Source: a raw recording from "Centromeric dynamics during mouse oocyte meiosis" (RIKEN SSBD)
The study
A collection of confocal time-lapses of living mouse oocytes in meiosis, made to follow SUMO, PIAS ligases, Sgo2 and PP2A at centromeres, and centromeric cohesion.

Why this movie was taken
It is one of a set in which oocytes express tagged SUMO2 or SUMO3, in a conjugatable (gg) or non-conjugatable (ga) form, or UBC9, the SUMO-conjugating enzyme. Going by the folder name, this oocyte expresses SUMO2-gg, the form that can be attached to target proteins. Green is the tagged SUMO; magenta is not named for this set and is probably H2B-mCherry, marking chromosomes. It is one of two recordings from the session, probably consecutive parts. Single panel, a maximum projection of 10 planes 2.7 µm apart, so depth is lost; 0.085 µm per pixel, field 30 µm. 112 frames about 6.62 min apart, 0 to 734.3 min; 2 are missing and black. The stage at the first frame is not recorded, and no treatment is stated. Jumps of the whole field are probably microscope re-centring. Images are smoothed, gamma 0.8, with one fixed contrast per channel; a weak channel may show mostly background. Bleaching is uncorrected. The recording was not selected and may be uneventful.

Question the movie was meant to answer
Where is conjugatable SUMO2 in the oocyte relative to the chromosomes, and does its distribution or level change over meiosis?

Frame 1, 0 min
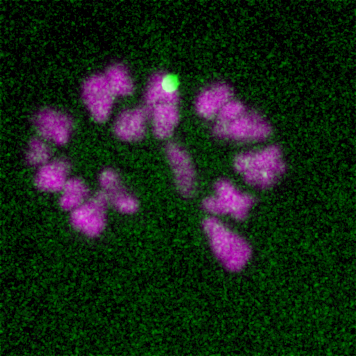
A mouse oocyte in meiosis I carries 20 bivalents, homologous pairs held together by crossovers and by cohesin along the sister chromatid arms. In other work, separase cuts arm cohesin at anaphase I, while Sgo2 and PP2A protect the centromeric cohesin that keeps sisters together until meiosis II. SUMO2 is a small protein that UBC9, helped by PIAS ligases, attaches to target proteins and that proteases remove. The gg form, with its intact di-glycine end, can be conjugated, so a local concentration may mark modified proteins, although free or non-covalently bound SUMO also contributes. The movie asks where this pool sits as the chromosomes align and divide.

The oocyte is probably in prometaphase I: its chromosomes (probably H2B) are condensed, stubby bodies spread in an open ring about 20 µm across, not on a plate, and the SUMO2 haze shows no nuclear boundary. Sibling oocytes recorded through nuclear envelope breakdown reach similar open or scattered sets about 75 to 100 min later, so this one probably broke down its envelope more than an hour ago. SUMO2 is concentrated in one round body about 1.6 µm wide overlapping a chromosome. It is probably left over from the nucleus, because in those siblings a similar body appears among the condensing chromosomes as the envelope breaks down; its identity is unknown, and projection leaves contact unproven. Only faint specks lie on other chromosomes, so centromeric enrichment is not established.

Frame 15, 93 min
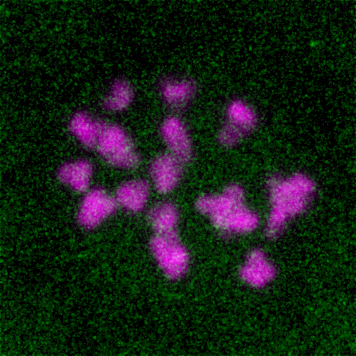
The oocyte stays in prometaphase I: its bivalents keep rearranging without forming a plate. The open ring loosens, and chromosomes shift neighbours and occupy its middle, ending as a scattered cluster. Microtubules of the unlabelled young spindle are probably pushing and pulling them before stable bi-orientation, which takes hours in mouse oocytes. No homologues visibly separate.

The SUMO2 body is already clear of chromatin by 13 min, so its initial overlap was probably projection or a loose contact, which weakens a centromeric reading. It shrinks in steps, from about 1.6 µm wide at 0 min to 1.3 µm by 13 to 40 min, 0.7 to 0.8 µm at 60 to 66 min and 0.3 µm at 86 min. It dims for one frame at 46 min but recovers at 53 min, probably a change of focus. From 79 min it also moves outward, so a faint speck some 16 µm from the chromosomes at 93 min is probably its last trace. In sibling oocytes a similar body also leaves the chromosomes as they spread, and in most it shrinks. This fits nuclear-derived material dissolving as SUMO proteases or M-phase kinases act, although drift out of the imaged depth could contribute. Bleaching alone is less likely, because the surrounding haze persists. A faint SUMO2 patch where chromosomes meet, at 46 to 66 min, does not last; no stable centromeric pool is evident.

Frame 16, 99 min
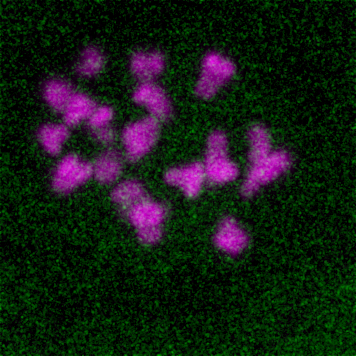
The oocyte is still in prometaphase I. Over these few minutes its bivalents mostly turn and separate from neighbours without travelling far. The whole set shifts together by about 3.5 µm, which is probably re-centring or drift and not spindle-driven movement, because most relative positions are kept. Within the set, a compact clump resolves into two branched bodies that still touch, and the mass beside it opens into a forked shape. Bivalents have arms that diverge around their crossovers, so rotation under unbalanced microtubule pulls could expose such forks, although overlapping chromosomes in projection could also make them. This is not homologue separation: the chromosomes remain scattered, with no plate and no two sets moving apart.

SUMO2 remains a diffuse haze with no reproducible spot on the chromosomes. The shift would carry the distant speck seen at 93 min to or beyond the edge of the field, so its fate is not shown. If centromeric proteins carry SUMO2 now, the amount is below what this imaging can detect.

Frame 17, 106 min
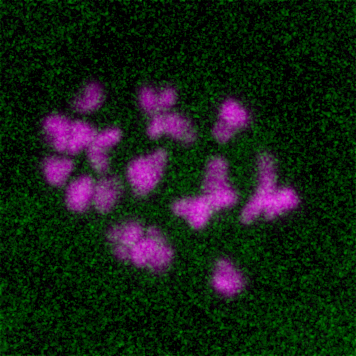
The oocyte remains in prometaphase I, and its bivalents reorient nearly in place. The whole set moves together by nearly 3 µm, again probably re-centring or drift. Once that is removed, most chromosomes change position relative to their neighbours by about 1 µm or less, and no plate forms. This fits bivalents turning under changing, unbalanced microtubule attachments, although the spindle is unlabelled.

One bivalent that looked like a single block now shows two side-by-side lobes less than 2 µm apart, still joined. Rotation probably brings its two halves into view; homologue separation is unlikely, because the lobes stay connected and the rest of the set is not dividing. The forked mass keeps its three arms, so its shape is not a momentary overlap, but one branched bivalent and two lying together remain possible. The two branched bodies still touch.

SUMO2 stays diffuse, with no distinct focus on any chromosome. Its haze is about 1.4 times stronger in the gaps between chromosomes than just outside the set. This could be a weak enrichment among the chromosomes or in the young spindle, but out-of-focus signal from chromosomes above and below could give the same difference.

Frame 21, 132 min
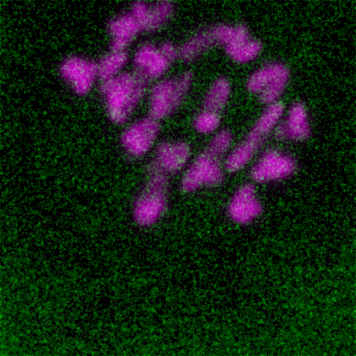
The bivalents are being stretched and turned, with no plate or homologue separation, so the oocyte is still in prometaphase I. The forked mass comes apart: a thin rod emerges from 112 min, and two compact bodies lie separate beside it by 132 min. It was therefore an overlap of several bivalents, not one branched one. The rod, now about 7 µm long, and several other elongated chromosomes point in roughly the same direction at 132 min. Microtubules are probably starting to pull homologous centromeres apart along a developing spindle axis while crossovers and arm cohesin resist, although rotation out of projection also lengthens shapes. Others remain compact, so attachment is probably not yet uniform.

A small SUMO2 spot appears between the two touching branched bodies at 119 min but is gone at 126 min; this one-frame focus does not establish a centromeric pool. SUMO2 haze is brighter than near the chromosomes mainly in the cytoplasm on one side of the set and dimmer on the opposite side. Between the chromosomes it stays slightly stronger than just outside. This one-sided gradient, probably from depth, gives no evidence that SUMO2 is excluded from the spindle region. The set's roughly 5 µm final shift is probably re-centring, and crops its edge.

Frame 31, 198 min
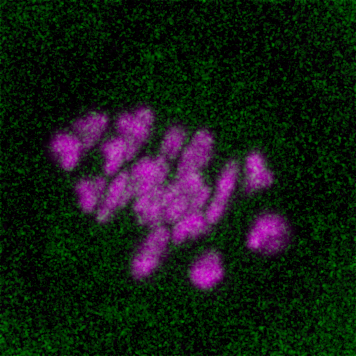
The bivalents are congressing: microtubules are probably converting the scattered set into a loose, early metaphase I plate. After an abrupt rearrangement by 146 to 152 min, the chromosomes fill the open middle and form an oblique band about 20 µm long, which persists from 165 min with smaller neighbour shifts. Many elongated bivalents now lie parallel, roughly across this band, as expected if homologous centromeres are pulled toward opposite poles while crossovers and arm cohesin hold the pairs together. This strengthens the earlier idea of a developing spindle axis. The band is still more than 10 µm wide and at least two compact bodies stay outside its crowded middle, so alignment is incomplete. No homologues separate into two sets.

SUMO2 forms no lasting focus on the aligned chromosomes; occasional pale specks do not persist. A very faint SUMO2 patch recurs about 10 to 11 µm from the middle of the set, on one side of the band, at 152, 165, 185 and 198 min. It is close to background, but its place beyond the bivalents' ends could mark a young spindle pole. The haze remains stronger on one side of the oocyte than the other, probably through depth, and shows no exclusion from the spindle region.

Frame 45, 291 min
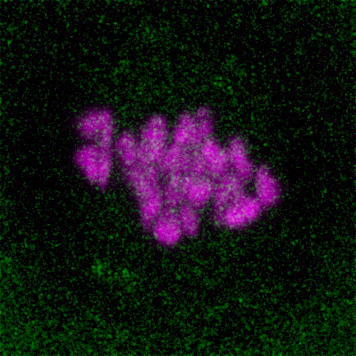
The oocyte's bivalents gather into a tighter metaphase I plate, probably as microtubules bring late chromosomes into balanced tension. The two compact outliers stay apart through 232 min. One then joins a neighbour at the plate edge by 258 min; the other touches the plate at 245 min, separates, and is absorbed by 291 min. The set shortens from about 20 to 17 µm, and most bivalents lie side by side across it. A pair at one end remains slightly apart, and no homologues separate, so alignment is not yet complete.

SUMO2 now forms clearer, small, irregular patches on both sides of the plate from about 225 min, roughly 20 to 22 µm apart, in line with the bivalents' long axes. On one side it is split into two spots about 11 µm apart. These are probably at broad spindle poles, perhaps with SUMO2 at several of the acentriolar organizing centres, although no pole marker confirms this. Similar faint spots beyond the plate in a companion SUMO2-ga oocyte suggest that conjugation is not required. One side is faint by 291 min, possibly from focus. SUMO2 still forms no lasting focus on the chromosomes.

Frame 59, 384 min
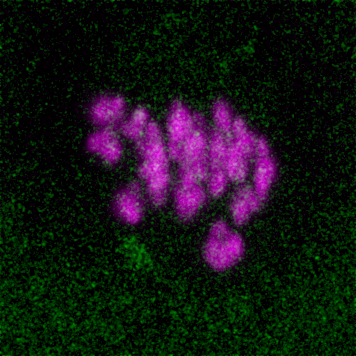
The metaphase I plate tightens slightly until about 337 min, then loosens. A compact chromosome body at the plate edge at 324 min is displaced poleward by 337 min, still joined to the plate by a thin stalk, and sits just beyond the plate at 351 min. It moves back toward the plate edge by 370 min but has not rejoined it at 384 min, when a second compact body also stands apart on the same side. These are probably bivalents with unbalanced or incorrect attachments, being pulled more strongly toward one pole while attachments are corrected. Meanwhile most others stay parallel, several as rods 6 to 7 µm long, and gaps open between them, consistent with bi-oriented tension held by arm cohesin. No two homologue sets separate, so this is not anaphase.

SUMO2 gathers into a clearer patch about 2 to 3 µm across from 364 min, beyond the plate on the stragglers' side and about 8 µm from its middle. Fainter patches lie roughly 18 to 20 µm away on the opposite side, strengthening the pole interpretation, though focus may explain the asymmetry. No reproducible SUMO2 focus appears on the chromosomes.

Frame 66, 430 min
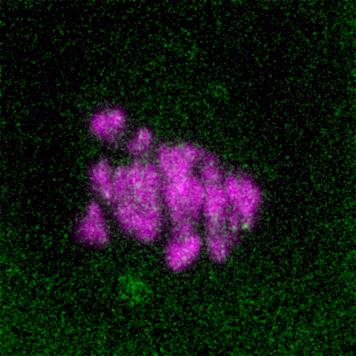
The oocyte remains in an unstable metaphase I: one stray bivalent is drawn back while others stay unaligned, so attachments are probably still being corrected. The larger straggler on the SUMO2-patch side shifts along the plate between 390 and 410 min, then stays in contact with it, moving about 2 µm closer to its middle by 430 min. The smaller straggler remains detached at one end. There, two bodies that touched at 384 min are more than 4 µm apart from 410 min, one displaced toward the opposite pole. They may be two poorly attached bivalents or one pair losing its connection, since projection cannot tell these apart. Most chromosomes remain in parallel bundles and no two sets separate, so anaphase has not begun.

The SUMO2 patch persists at a similar distance from the plate, with faint patches about 18 µm away on the other side, further supporting a pole-associated pool. Its final shift with the chromosomes is probably re-centring. From 404 min SUMO2 over the chromosomes as a whole also stands about 1.3 times further above the haze beside them than at 370 to 384 min, while H2B changes little. The step follows a missing frame, so focus could contribute. A speck on a chromosome at 430 min is not yet evidence of centromeric SUMO2.

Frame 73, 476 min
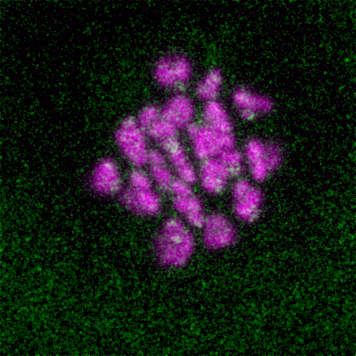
The metaphase I spindle is probably tipping toward the viewing axis, so its plate is now seen obliquely, nearer face-on. Between 437 and 463 min the side-by-side bundles open into a rounded array about 16 by 18 µm. The two pole-side SUMO2 patches draw together from about 18 µm apart at 430 min to 15 µm at 443 min, as tipping would foreshorten them; one then touches the plate edge by 450 min and is lost. The fainter one again lies 9 to 12 µm out at 450 to 463 min, so spindle shortening or shifting chromosomes may contribute. The array also turns about 20° in the image plane between 456 and 476 min.

About 18 to 20 bodies can be resolved, near the 20 bivalents expected, which argues against wholesale homologue separation. Outer chromosomes look compact, one briefly ring-like at 470 min, as bivalents might viewed nearly end-on; central rods remain slanted, so the turn is incomplete. Some earlier "stragglers" may therefore have been edge bivalents of a tilting plate, which weakens my reading of attachment errors.

More SUMO2 now collects on the chromosomes: it rises about 1.5-fold above the nearby haze from 430 to 476 min, while the haze and H2B stay level. This favours recruitment to chromosomes, perhaps by conjugation. Faint specks at 476 min shift between frames, so centromeric enrichment remains unproven.

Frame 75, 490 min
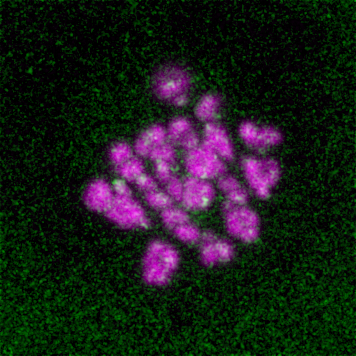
The oocyte remains in metaphase I with its bivalents still joined, and the partly tipped plate is being jostled more than reorganised. The array seems to rock by a few degrees one way by 483 min, then back past its starting angle by 490 min, probably because the spindle is swivelling as spindle or cytoplasmic forces act on it. Within it, bivalents turn: a central block looks round, about 2.7 µm wide, by 490 min, while neighbouring rods line up end to end as a beaded chain, probably several bivalents overlapping. One outer body comes into contact with its neighbour. No two homologue sets separate.

SUMO2 specks on chromosomes are more noticeable. Two near the central rods at 483 min do not clearly persist, but a pale patch appears to stay with one small chromosome through all three frames, and another lies at the rounded bivalent's edge at 490 min. Mouse centromeres lie at chromosome ends, so centromeric SUMO2 is possible, but the signal is near background and lacks a centromere marker. No pole-associated patch has returned.

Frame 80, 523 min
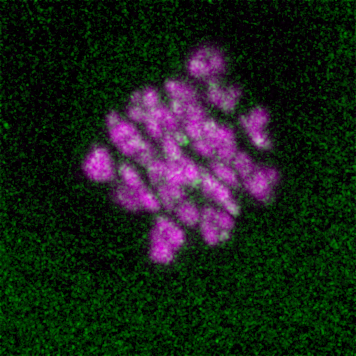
The oocyte remains in metaphase I, and its bivalents are coming back into parallel alignment. At 496 to 509 min many look compact and jumbled. By 516 min several become slanted rods sharing one axis, and at 523 min they form parallel rows, some rods about 5 µm long. The spindle has probably tipped partly back toward the image plane, showing bivalents side-on again, although restored tension on homologous centromeres could also elongate them. The array keeps roughly its previous size and its outer bodies stay peripheral, so homologues have not separated into two sets. The contact I noted at 490 min was transient: that outer body is apart again by 496 min.

SUMO2 continues to build up over the chromosomes as a whole, rising about 1.2-fold above a nearly level haze. Specks recur in the gaps among the central chromosomes, and two are distinct at 523 min, nearly 4 µm apart. They lie beside chromatin and change position between frames, so they could be centromeric ends or material of a tilted pole seen through the array. The pale patch on the small chromosome fades by 516 min, weakening it as a stable centromeric pool.

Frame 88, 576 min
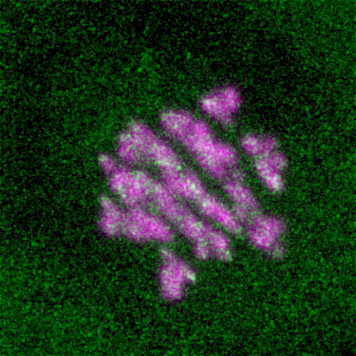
The oocyte is still in metaphase I, with its bivalents now drawn into clearer parallel alignment. Between 542 and 556 min the jumbled centre resolves into slanted rows, and by 569 min several ends look narrow or pointed, as expected if kinetochores are pulled poleward against crossovers and arm cohesin. The spindle has probably also tipped further back toward the image plane. The longest row, about 12 µm, is probably several overlapping bivalents; anaphase has not begun, because no two sets part. The peripheral round body beside a flank bivalent closes onto it by 542 min.

SUMO2 rises in two places. Over the chromosomes it gains about 1.3-fold above the haze, and the cytoplasmic haze itself doubles, through continued expression, changing depth or both. SUMO2 also stays at the pointed tip of one central rod from 542 to 569 min, moving with it, but is no longer distinct at 576 min. Mouse centromeres lie at chromosome ends, so this is the best centromeric candidate so far, though on one chromosome and without a marker. A faint SUMO2 patch reappears about 12 µm out beyond one side of the plate, roughly along the rods' axis, by 569 to 576 min, perhaps the pole-associated pool returning.

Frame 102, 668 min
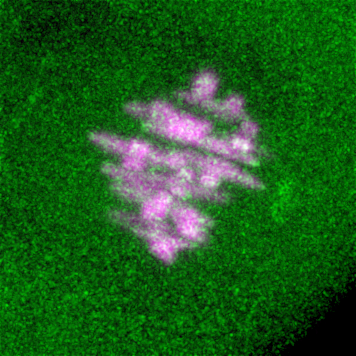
The oocyte is still in metaphase I, with its bivalents under what is probably stronger poleward pull while the spindle swivels. Several blunt rods become slender with tapered ends by 655 to 668 min, as expected if kinetochores stretch bivalents whose arms remain linked. The longest rows, up to about 15 µm, probably contain several overlapping bivalents. Their shared axis turns by roughly 25°, mostly after 635 min. The detached body at one flank joins the crowded plate by 655 to 668 min, while compact bodies elsewhere become jumbled. No two sets separate, so anaphase is not established.

From 602 min a thin, beaded SUMO2 line at least 6 µm long lies beyond the rod tips on one side, parallel to the plate and 12 to 14 µm from its middle. It recurs through 668 min and turns with the bivalents, as expected for a broad, flat spindle pole seen edge-on. By 668 min a patch also lies about 9 µm out on the opposite side, supporting pole-associated pools at both ends. SUMO2 specks recur at rod tips, notably at 609 and 655 min, but not reproducibly on each chromosome. The cytoplasmic haze more than doubles from 576 to 668 min, through continued expression or changing depth, while the chromosome signal above it stays level. The oocyte's edge enters view mainly through re-centring, so spindle migration to the cortex is not demonstrated.

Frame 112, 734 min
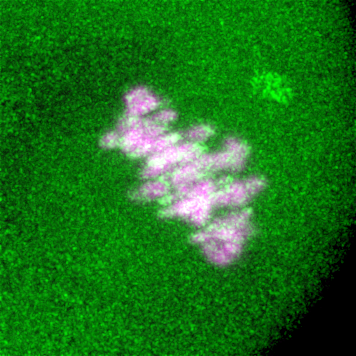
The oocyte ends the recording still in metaphase I, its bivalents drawn into a narrower plate while the spindle swivels. The shared axis of the bivalents turns by roughly 40°. The SUMO2 patch swings the same way, by about 55° from its 668 min position, staying 9 to 11 µm from the plate centre, strong support for a pole-associated pool. It brightens by 734 min, perhaps through gathering or improved focus; no clear opposite patch remains.

The long rows break up after 701 min. The plate keeps its length of about 16 µm but narrows from 14 or 15 to about 10 µm, and its H2B signal brightens, as staggered bivalents probably converge on the equator or the plate turns edge-on. This makes overlap, more than stronger stretching, the better explanation for the longest rods at 668 min. No homologues separate, although companion SUMO2-ga and SUMO3-gg oocytes divide by about 364 and 536 min of their recordings; persistent checkpoint signalling is one possible cause.

SUMO2 over the chromosomes rises about 1.4-fold above the haze, more than H2B does. Relative to H2B, pole-facing tips carry about 1.5 times as much SUMO2 as the plate middle at 688 to 714 min, favouring centromere-proximal enrichment, but this nearly vanishes by 734 min as the middle brightens too. Without a centromere marker it stays unproven.

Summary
The mouse oocyte condenses its chromosomes into bivalents, which spindle microtubules pull toward opposite poles while crossovers and arm cohesin resist. In other work, separase later cuts that cohesin. Here, an open ring of bivalents at 0 min, probably prometaphase I more than an hour after nuclear envelope breakdown, becomes a scattered, partly elongated set by 132 min, a loose band by 165 min and a tighter plate by 291 to 337 min. Gaps and stragglers at 324 to 430 min suggest attachment correction, but between 437 and 463 min the plate opens into a rounded array, probably because the spindle tips, so some stragglers may have been edge bivalents. Parallel alignment returns by 523 to 576 min. The bivalents' axis then swivels, and by 734 min they form a narrower plate. No homologues separate, so anaphase I is not seen. Meanwhile, SUMO2 goes from one round body (0 to 86 min) to patches probably at poles (clear from about 225 min), and from about 404 min it builds up over the chromosomes.

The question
The movie answers in good part. Early SUMO2 is mostly haze plus one body that soon lies clear of chromatin. Patches 8 to 13 µm from the plate centre, along the bivalents' axis (251, 384, 734 min), are probably pole-associated; one takes the form of a line parallel to the plate (602 to 668 min). Over the chromosomes, SUMO2 rises nearly threefold above the nearby haze between 384 and 576 min, while H2B stays level; the haze itself rises mainly after about 523 min. In a companion SUMO2-ga oocyte the haze also brightens before division, but chromosomes stay only 4 to 13% above it. This favours conjugation-dependent recruitment to chromosomes, though one oocyte of each cannot prove it. Pole-facing tips are richest relative to H2B at 688 to 714 min, so centromere-proximal enrichment is possible but unproven without a marker. Later meiosis is not covered.

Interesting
1. The SUMO2 body shrinks from 1.6 to 0.3 µm by 86 min while moving away from the chromosomes. Sibling oocytes show a similar body appearing among chromosomes at nuclear envelope breakdown, so it is probably nuclear-derived, perhaps dissolved by SUMO proteases or M-phase kinases. Confidence is fairly high for the loss and low for its identity. Image deeper stacks with PML or coilin markers, and inhibit SUMO proteases.

2. The probable pole pool is uneven, and at 734 min the only distinct patch is on the side nearer the visible oocyte edge. In other mouse oocytes the cortical spindle half holds more microtubule-organizing centres (PMC6063951), which would fit, but the other pole could be out of focus. Similar spots in the SUMO2-ga oocyte suggest non-covalent binding. Confidence is fairly high for pole association and low for true asymmetry. Co-image pericentrin and tubulin in full volumes, comparing SUMO2-ga.

3. The bivalents stay joined beyond 12 hours while their axis swivels about 40° (668 to 734 min). Companion SUMO2-ga and SUMO3-gg oocytes divide by about 364 and 536 min, so the imaging does not block anaphase in every oocyte. The checkpoint could remain active, or conjugatable SUMO2 or this oocyte's own state could delay it; weak spindle anchoring could explain the swivel. Confidence is high that no anaphase is seen, low for the cause. Time division in many SUMO2-gg, SUMO2-ga and uninjected oocytes, follow securin, and inhibit Mps1; track the spindle with an actin marker.

